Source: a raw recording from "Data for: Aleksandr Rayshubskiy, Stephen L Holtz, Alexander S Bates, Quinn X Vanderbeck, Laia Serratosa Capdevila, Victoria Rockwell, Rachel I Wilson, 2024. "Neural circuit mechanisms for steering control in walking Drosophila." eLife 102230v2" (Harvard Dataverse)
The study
The collection holds 177 two-photon trials of the central complex in living Drosophila, inferred to be tethered on a ball, from four experimental and four control flies. Labels suggest GCaMP6f in E-PG compass neurons (60D05), with pump puffs (presumably ATP) meant to activate P-EN1 neurons through the channel P2X2.

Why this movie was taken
It is one of the control recordings, inferred to carry P2X2 without a P-EN1 driver. No puff was logged and puff times are unknown. Top panel: green is channel 1 (inferred GCaMP6f, brighter when calcium rises), magenta is the red detector (source unknown). Bottom panel: green dF/F of the same field, black-red-yellow-white for 0 to 2.3, relative to each pixel's 20th percentile. There are 250 frames, 0.2421 s apart, covering 60.5 s. Each frame averages 3 volumes of 16 planes (nominal step 6 µm), so depths overlap. The images are spatially smoothed, without motion correction, so brain movement can also change dF/F. The neuropil is not named and may extend out of the field; orientation and scale are unknown. Walking is not shown.

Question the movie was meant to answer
In a control fly, does the green calcium signal change over the minute, and if so where and when?

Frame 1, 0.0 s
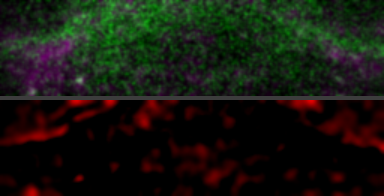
The neurons being filmed are probably E-PG compass cells. In other work, each one links a wedge of the ellipsoid body to a glomerulus of the protocerebral bridge and also sends an axon to the gall (PMC5440168). Excitatory feedback and broad inhibition are thought to confine activity to one calcium bump in the ellipsoid body, which appears as a matching peak in each half of the bridge. The bump tracks heading as the fly turns, because P-EN neurons carry turning signals that push it around the ring. ATP puffed onto P2X2-expressing P-EN1 cells should disturb it. This control presumably lacks the P-EN1 driver, so any change here should reflect spontaneous or walking-related activity, or a nonspecific effect of a puff, though none was logged.

At the start, GCaMP6f marks a broad arch around a dimmer centre, probably the upper part of the ellipsoid body ring. Inside the arch calcium is close to each pixel's low baseline, with only weak scattered patches, so the E-PG population shows no obvious bump. The thin streaks along the sloping outer edges are best read as movement: the brain sits displaced by about 4% of the field height, carrying bright tracts over dim surroundings. That displacement also lowers the measured calcium inside the ring, so a weak bump cannot be excluded.

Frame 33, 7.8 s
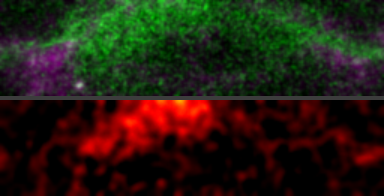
The E-PG population now carries a calcium bump that changes position within seconds, probably as the fly's heading estimate turns. Once the brain settles, a strong bump is already present over the crown and one shoulder at 0.7–1.0 s. It fades by 1.2 s, and GCaMP6f signal is next raised on the flank beside a fixed bright spot (the near flank) at 1.9 s. A faint arc crosses the crown at 2.4 s and weak activity lies on the opposite, far shoulder by 2.7–3.6 s. Near-flank cells are active again at 4.4–5.1 s. The bump then forms strongly at the crown, peaking at 5.8 s, and by 7.8 s it has dimmed and spread down the near shoulder.

One dominant patch around a dimmer centre fits the ellipsoid body ring, whereas the bridge should show paired peaks. The crown arc suggests that neighbouring cells carried activity from the near flank to the far shoulder. The return between 3.9 and 4.4 s leaves no clear trace, so its route is unknown.

After the first half-second the arch's outline stays nearly fixed while raw GCaMP6f brightens locally, so brain movement is an unlikely cause. With P-EN1 presumably unable to respond to ATP, ordinary turning input from P-EN cells is the likeliest driver, but walking is not shown.

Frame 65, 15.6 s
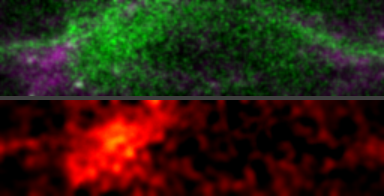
The E-PG bump swings down the near flank, sweeps under the dim centre to the lower far side, and then comes back, as expected if the fly's heading estimate turned one way and reversed. GCaMP6f activity strengthens from the crown onto the near shoulder by 8.7–9.0 s and occupies the near flank from about 9.2 s, where it stays for more than three seconds and peaks at 12.4 s. It then sinks to the lower flank by 12.9 s and is strongest on the lower far side at 13.1–13.4 s. By 13.8 s it is back below the near flank, climbs that flank through 15.1 s, stretches toward the crown at 15.3 s and is dimmer there by 15.6 s.

These overlapping positions favour neighbouring E-PG cells handing activity along, probably under P-EN turning input, rather than a jump. The passage beneath the dim centre is direct support for the ring reading: the upper edge of the lower ring is visible, though dim. The long stay on one flank beside a quiet opposite side fits excitation holding one heading under broad inhibition.

The thin tract along the near outer edge brightens while the near flank is active. It probably consists of E-PG neurites carrying calcium, since the brain's other landmarks stay still.

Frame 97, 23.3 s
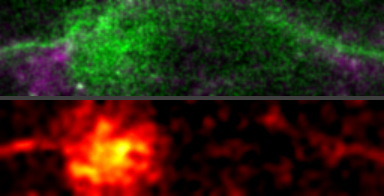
The E-PG bump repeatedly weakens and re-forms, mostly on the near flank, probably because the fly's heading estimate swings about while the drive to the compass is low. GCaMP6f activity fades on the near flank to a faint remnant at 16.3 s, rebuilds among the same cells by 17.0–17.3 s, then sinks to the lower flank by 18.0–18.5 s. From 18.7 to 20.4 s no clear bump exists, only a faint trace on the far shoulder at 19.0 s. A moderate bump appears at the crown at 20.7 s, passes weakly to the near flank by 21.4 s, and is almost gone at 22.1 s. It then re-enters low on the near flank at 22.4 s and climbs to a strong peak at 23.1 s, still high at 23.3 s.

The rebuilding at one place suggests that the circuit kept its heading while activity was low. In other work, the E-PG bump weakens during slow rotation (PMC5440168), so the fly may have been nearly still, though walking is not shown. The sinking at 18 s and the upward entry at 22.4 s fit movement through the lower ring, but the faint interval hides the route between.

Raw GCaMP6f brightens too and the brain does not shift, supporting real calcium changes. The brighter outer tracts at 23.1–23.3 s probably reflect calcium in E-PG neurites. An unlogged puff remains possible, but nothing here identifies one.

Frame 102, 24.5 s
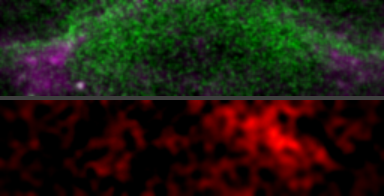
The E-PG bump gives up one flank and re-forms on the opposite shoulder within about half a second. The near flank, past its 23.1 s peak, is still strong at 23.6 and 23.8 s. GCaMP6f then falls to a weak remnant by 24.1 s, as a faint patch appears on the far shoulder. By 24.3 s the old flank is near baseline, and by 24.5 s the new patch is a little stronger and stretches from near the crown down the far flank, though far dimmer than the old bump.

No strong activity crosses the crown, and none is evident low in the ring, where the sweep at 13.1–13.6 s was visible. The bump may therefore have jumped, as new excitation took over and broad inhibition silenced the old site. A turn too fast for each cell to build up much calcium could look the same. The weak new bump could still be building.

The near outer tract dims at the same moment, as expected if it holds neurites of the cells that have just fallen silent. The brain's landmarks do not move, so the opposite changes on the two sides are more likely real calcium than displacement. Such speed suggests that the faint moments around 19–20 and 22.1 s could include brief transitions as well as true weakening.

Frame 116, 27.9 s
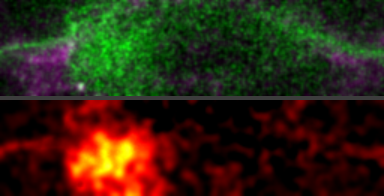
The E-PG bump finishes building on the far shoulder, then returns to the flank it left at 24.1 s, apparently by the lower side of the ring. GCaMP6f signal stays weak at 25.0 s, spreads from the crown's far side down the shoulder by 25.5 s and is strong and compact by 25.8 s, while the old flank is silent, as broad inhibition would predict. By 26.2 s the shoulder has collapsed to a remnant and faint activity lies along the lower edge, on both sides of the midline. That activity gathers below the near flank at 26.7 s, strengthens there by 27.5 s, and fills the flank by 27.9 s.

This upward entry, with the crown quiet, favours travel through the lower ring over a jump, reversing the downward part of the path at 12.6–13.4 s. P-EN input during a turn probably drives it. The dim crossing may reflect activity outside the field, or fast movement giving each cell little time to accumulate calcium.

The shoulder loses about 70% of its calcium signal between two successive frames. The near flank lost a similar share as quickly at 24.1 s, and no landmark shifts either time, so a rapidly departing bump explains it better than brain movement. The near outer tract brightens again by 27.9 s as the near flank becomes active.

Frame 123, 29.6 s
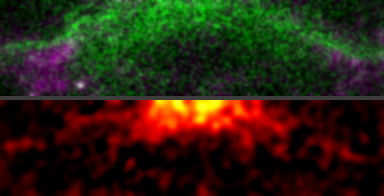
The E-PG bump holds one heading for over a second, then shifts from the flank to the crown within about half a second. From 27.9 to 29.2 s, the same flank cells keep GCaMP6f activity high while the rest of the visible ring stays quiet, which fits recurrent excitation sustaining a bump under broad inhibition. Activity retreats from the lower edge, hinting at a slow creep toward the crown. At 29.4 s the flank is weak, a faint band spans the shoulder and a patch appears at the crown; by 29.6 s the crown is strong and the flank near baseline.

The shoulder band favours a rapid sweep through neighbouring cells, continuing the rotation from the lower edge since 26.2 s, probably driven by P-EN input in a turn. A jump remains possible, because averaging volumes could blend old and new bumps. The compact bright spot barely moves, arguing against a large sideways brain shift, though not a depth shift.

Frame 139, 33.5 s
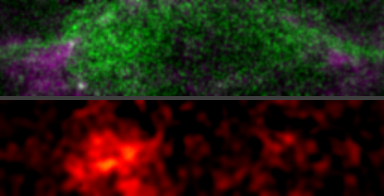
The E-PG bump probably makes most of a circuit of the ring in one direction, pausing partway. From the crown at 29.6 s, activity spreads onto the shoulder farther from the fixed bright spot by 30.4 s. The same cells then reach high GCaMP6f signal at 30.9 s and hold it at 31.6 s, extending slightly farther down that flank while the opposite side stays quiet. This fits recurrent excitation holding one heading under broad inhibition.

By 32.3 s the bump has weakened sharply, with faint activity along the lower edge. At 32.8 s only dim patches remain low on both sides, and by 33.5 s a moderate bump has formed on the flank beside the bright spot. The crown stays quiet, so P-EN input probably pushed activity through the lower ring, although a jump remains possible. The bright spot hardly moves and raw GCaMP6f changes sides too, which argues against sideways brain shift. The weaker new bump may still be building.

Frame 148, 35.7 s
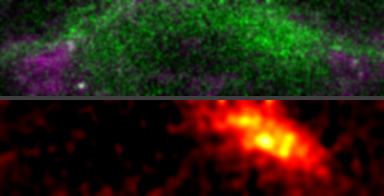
The E-PG bump leaves the flank beside the bright spot and, after nearly a second with no dominant peak, re-forms strongly on the opposite shoulder. The near flank gains only slightly more GCaMP6f signal, to a modest peak at 33.8 s, stays moderate at 34.0 s and falls to a remnant by 34.3 s. At 34.5 s faint activity lies along the lower edge and up the far side, at 34.7 s both lower sides are faintly active, and at 35.0 s weak patches remain low on the near flank and across the far one. By 35.5 s the far shoulder is clearly active, and by 35.7 s its bump is broader and reaches toward the crown, while the old side is silent.

The quiet crown and faint low signal favour a return through the lower ring, probably under P-EN turning input. Alternatively, the bump weakened and two sites competed until recurrent excitation and broad inhibition let one win. The matching local rise in raw GCaMP6f supports a real calcium increase.

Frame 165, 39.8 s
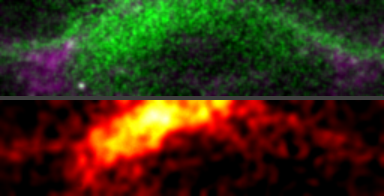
The E-PG bump now crosses between flanks over the crown, giving the clearest visible link so far between the two sides. The far-shoulder cells stay active through 36.4 s, then by 37.2 s peak GCaMP6f signal has moved to the crown while the shoulder is still active. Activity then lingers at the crown for about two seconds, dimming by 37.9 s and recovering by 39.1 s without leaving. By 39.8 s it fills the near shoulder and flank, still joined to the crown, with only a weak tail on the far side.

That overlap favours neighbouring cells handing activity along, probably under P-EN turning input: a short step, a near-constant heading, then a fast turn. The long final bump may include slowly decaying calcium in cells just left behind. The dimming could mean slower walking, activity beyond the cropped crown or a depth shift. The bright spot stays put while raw GCaMP6f changes sides, again arguing against sideways brain movement.

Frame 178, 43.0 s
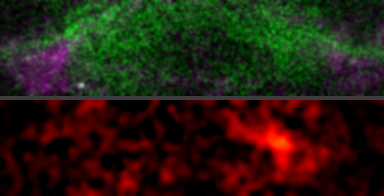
The E-PG bump continues past the crown and down the near side, so activity has now travelled most of the way around the probable ring in one direction since 36.4 s. GCaMP6f signal peaks on the near shoulder at 40.1–40.3 s, where it exceeds the dF/F scale and is the strongest so far, stays there at 40.8 s, then stretches down the flank by 41.3 s. By 42.0 s the shoulder has quieted and strong activity fills the lower flank, curving inward at the lower edge. It dims at 42.5 s. At 42.8 s a fading near-flank bump and a faint far-shoulder patch coexist, and by 43.0 s only the far one, still weak, remains.

The overlapping downward steps favour neighbouring cells handing activity along, probably under P-EN turning input, opposite to the rotation seen around 26–31 s. The last crossing is less clear. The crown stays quiet, but the lower far side shows no distinct signal either, so the bump could have run quickly beneath the dim centre or jumped.

Both outer tracts brighten at 40.3 s, most strongly on the near side. They probably share the calcium rise of the near shoulder, because raw GCaMP6f rises there too while the brain stays in place.

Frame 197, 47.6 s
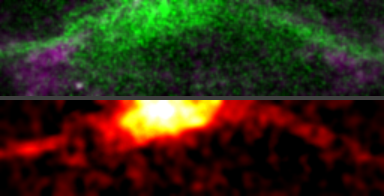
The E-PG bump weakens to a faint trace, then regains strength at the crown while creeping onward in the same rotational direction as since 36.4 s. GCaMP6f activity stretches from the far flank to the crown at 43.7 s, retreats toward the crown at 44.5 s, and leaves only a faint trace at the crown's cropped edge by 45.2 s. It is back at the crown by 45.7 s, extends across the crown and far shoulder at 46.2 s, and surges at the crown from 46.9 s. The peak at 47.4 s exceeds the dF/F scale, and by 47.6 s it is still among the strongest bumps so far, spreading toward the near shoulder as the far tail fades.

This slow drift, then rapid strengthening, could mean the fly paused and resumed walking, with recurrent excitation rebuilding the bump near its old heading. In other work, the E-PG bump is weaker during slow rotation (PMC5440168). At 45.2 s, however, the bump may have sat beyond the crop.

The surge also appears in raw GCaMP6f and the brain does not shift, so it is probably real calcium. The outer tracts brighten modestly with it, as E-PG neurites sharing the activity might. A nonspecific puff effect cannot be excluded.

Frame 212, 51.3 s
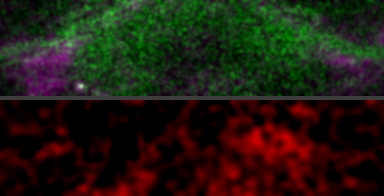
The E-PG bump finishes its rotation onto the near flank, beside the bright spot, then reverses over the crown and weakens on the far side, probably because the fly's heading estimate turned back. The crown peak gives way by 48.1 s to a broader, weaker bump on the near shoulder and flank. The same cells hold it, dimming, at 48.8 s. By 49.6 s activity leans back toward the crown, and by 50.1 s it is compact and stronger there while the flank quiets.

At 50.5 s faint GCaMP6f signal spans the crown and far shoulder, and by 51.3 s only a weak far-side patch remains, with scattered activity at the lower edge. These overlapping positions favour P-EN input handing activity backward through neighbouring cells. The slow dimming before the reversal may reflect a pause in walking, and the final weakness could mean lost drive, or a bump moving on too quickly for calcium to build up in each cell. The near outer tract fades by 50.5 s as activity leaves the near side, in keeping with the tract carrying E-PG neurites.

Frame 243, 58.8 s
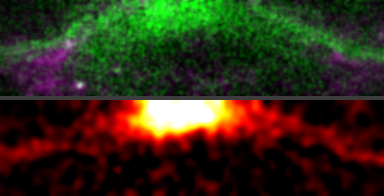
The E-PG bump completes another turn around the ring, reverses on the far shoulder, and flares at the crown. The weak far-side patch of 51.3 s does not stay: activity spreads along the lower edge at 51.5 s and gathers low on the near flank at 51.8–52.0 s, continuing the rotation begun at 49.6 s. Calcium then shifts back to the far shoulder, moderate at 52.5–52.7 s, after a moment at 52.2 s when both sides are faint. Only faint, mostly low patches remain at 53.5–53.7 s. The near flank is active at 54.7–55.6 s, and a modest bump passes over the crown at 56.1–56.9 s, again in the reversed direction and probably under P-EN input.

After almost vanishing at 57.3 s, GCaMP6f signal re-forms from the crown down the far shoulder at 57.8–58.1 s, then slides back to the crown by 58.3–58.6 s, so the heading estimate has probably turned again. By 58.8 s the crown exceeds the dF/F scale, rivalling the peaks at 40.1–40.3 and 47.4 s. Renewed walking or a fast turn could boost it.

The large raw rise, confined to the crown, with no shift of the brain, favours real calcium. The quiet lower neuropil fits broad inhibition. A nonspecific puff effect remains possible.

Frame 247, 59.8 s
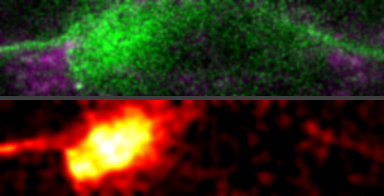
The E-PG bump is handed from the crown to the near flank in about half a second, continuing the rotation that began on the far shoulder at about 58 s, probably because the fly's heading estimate keeps turning fast. Crown cells hold off-scale GCaMP6f activity through 59.3 s, which makes the flare more than a momentary flicker, and the bump leans onto the near shoulder by then. At 59.5 s weaker activity bridges crown and flank. By 59.8 s it is compact and strong on the flank, while the crown is nearly quiet.

This continuous bridge favours P-EN input pushing activity through neighbouring cells, although averaged volumes could blend old and new sites. Recurrent excitation and broad inhibition would then re-form the single bump. The bright spot stays put and raw GCaMP6f moves too, so displacement is an unlikely cause. The near outer tract brightens as the flank does, probably through calcium in E-PG neurites.

Across the minute, this control's calcium changes repeatedly as a wandering bump, with no identifiable puff response.

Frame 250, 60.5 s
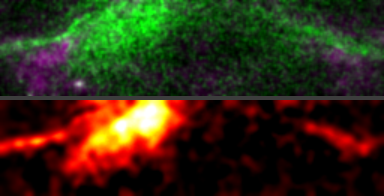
The E-PG bump pauses on the near flank, then swings back toward the crown as the recording ends, probably because the fly's heading estimate reverses once more. The flank cells keep GCaMP6f signal high through 60.0 s, including low on the flank. By 60.3 s that lower end is dimming while activity stretches up the shoulder, and by 60.5 s the peak lies high on the shoulder with only a fading tail behind it.

The old and new positions overlap throughout, so neighbouring E-PG cells are probably handing activity along under P-EN turning input, more gently than in the preceding half-second sweep. The tail may be calcium still decaying in cells just left. The brain drifts slightly in these last frames, by under 2% of the field height, too little to account for the bump's move, and raw GCaMP6f shifts with it. The drift may sharpen the outer tracts, although they also brighten with near-side calcium.

The bump is still strong and single at the end, so this control's compass appears active through much of the minute, with no change attributable to a puff.

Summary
E-PG compass neurons probably form the ellipsoid body ring, whose upper part fills the field. In other work, excitatory feedback and broad inhibition hold their activity in one bump, which P-EN neurons shift as the fly turns (PMC5440168). Here GCaMP6f shows a mostly single bump that wanders for the whole minute. It is at the crown by 0.7–1.0 s and again at 5.6–7.0 s, holds the near flank from about 9 to 12.6 s, sweeps under the dim centre to the lower far side at 13.1–13.4 s and returns. It fades and re-forms between 16 and 23 s, moves to the far shoulder at 24–26 s, and returns by 27.9 s, apparently through the lower ring. It then passes to the crown at 29.6 s and is on the far shoulder by 30.4–30.9 s. From 36.4 to 42.3 s it rotates the opposite way. After a faint moment at 45.2 s it surges at the crown at 47.4 s, reverses from 49.6 s, runs round by the lower near flank at 51.8 s, and fades to weaker patches. It re-forms on the far shoulder at 57.8 s, flares at the crown at 58.8–59.3 s, and swings to the near flank and partly back by 60.5 s. Turning is the likely driver, but walking is not shown.

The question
Yes: calcium in this control changes throughout the minute, mainly as a bump moving around the probable ring. The movie clearly shows that it changes, and where and when, but answers only partly why. Frames at 13.4 s (lower far side), 35.7 s (far shoulder), 47.6 s (crown) and 60.5 s (near shoulder) show it, against almost no bump at 20.2 s. The 0.0 s frame is a poor comparison, because the brain is displaced for the first half-second. Afterwards it stays nearly still while raw GCaMP6f changes with dF/F, supporting real calcium changes. The thin outer tracts brighten mainly with the near flank and shoulder, in this and two other trials of the fly, so they probably carry E-PG calcium rather than report depth shifts. Those trials also show a single wandering bump. No change can be tied to a puff, but unknown puff times prevent excluding a nonspecific effect.

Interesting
First, the bump fades almost completely, then returns strongly (45.2 to 47.4 s at the crown; 57.3 to 58.8 s, re-forming on the far shoulder before reaching the crown). The display clips at about 40.2, 47.4 and 58.8–59.3 s, so these peaks cannot be ranked. Walking or arousal could raise E-PG gain. I am confident of the raw rise but unsure of the cause, since activity may hide beyond the crop. Ball tracking, a wider field and a calcium-independent marker would test it.

Second, the bump pauses, then moves within about half a second (27.9–29.6 s; 58.8–59.8 s). This could reflect saccade-like turns, or a network with preferred resting positions. I am moderately sure of the timing. Comparing bump speed with turning speed would separate these.

Third, side-to-side changes that leave the crown quiet may use two routes. At 13.1–13.6, 26.2–27.2 and 32.3–33.0 s activity appears low in the ring, favouring a sweep beneath the centre. At 24.1–24.5 and 42.8–43.0 s neither the crown nor the lower far side lights up, so a jump is possible, as is a sweep too fast to resolve. Faster imaging of the whole ring would decide.

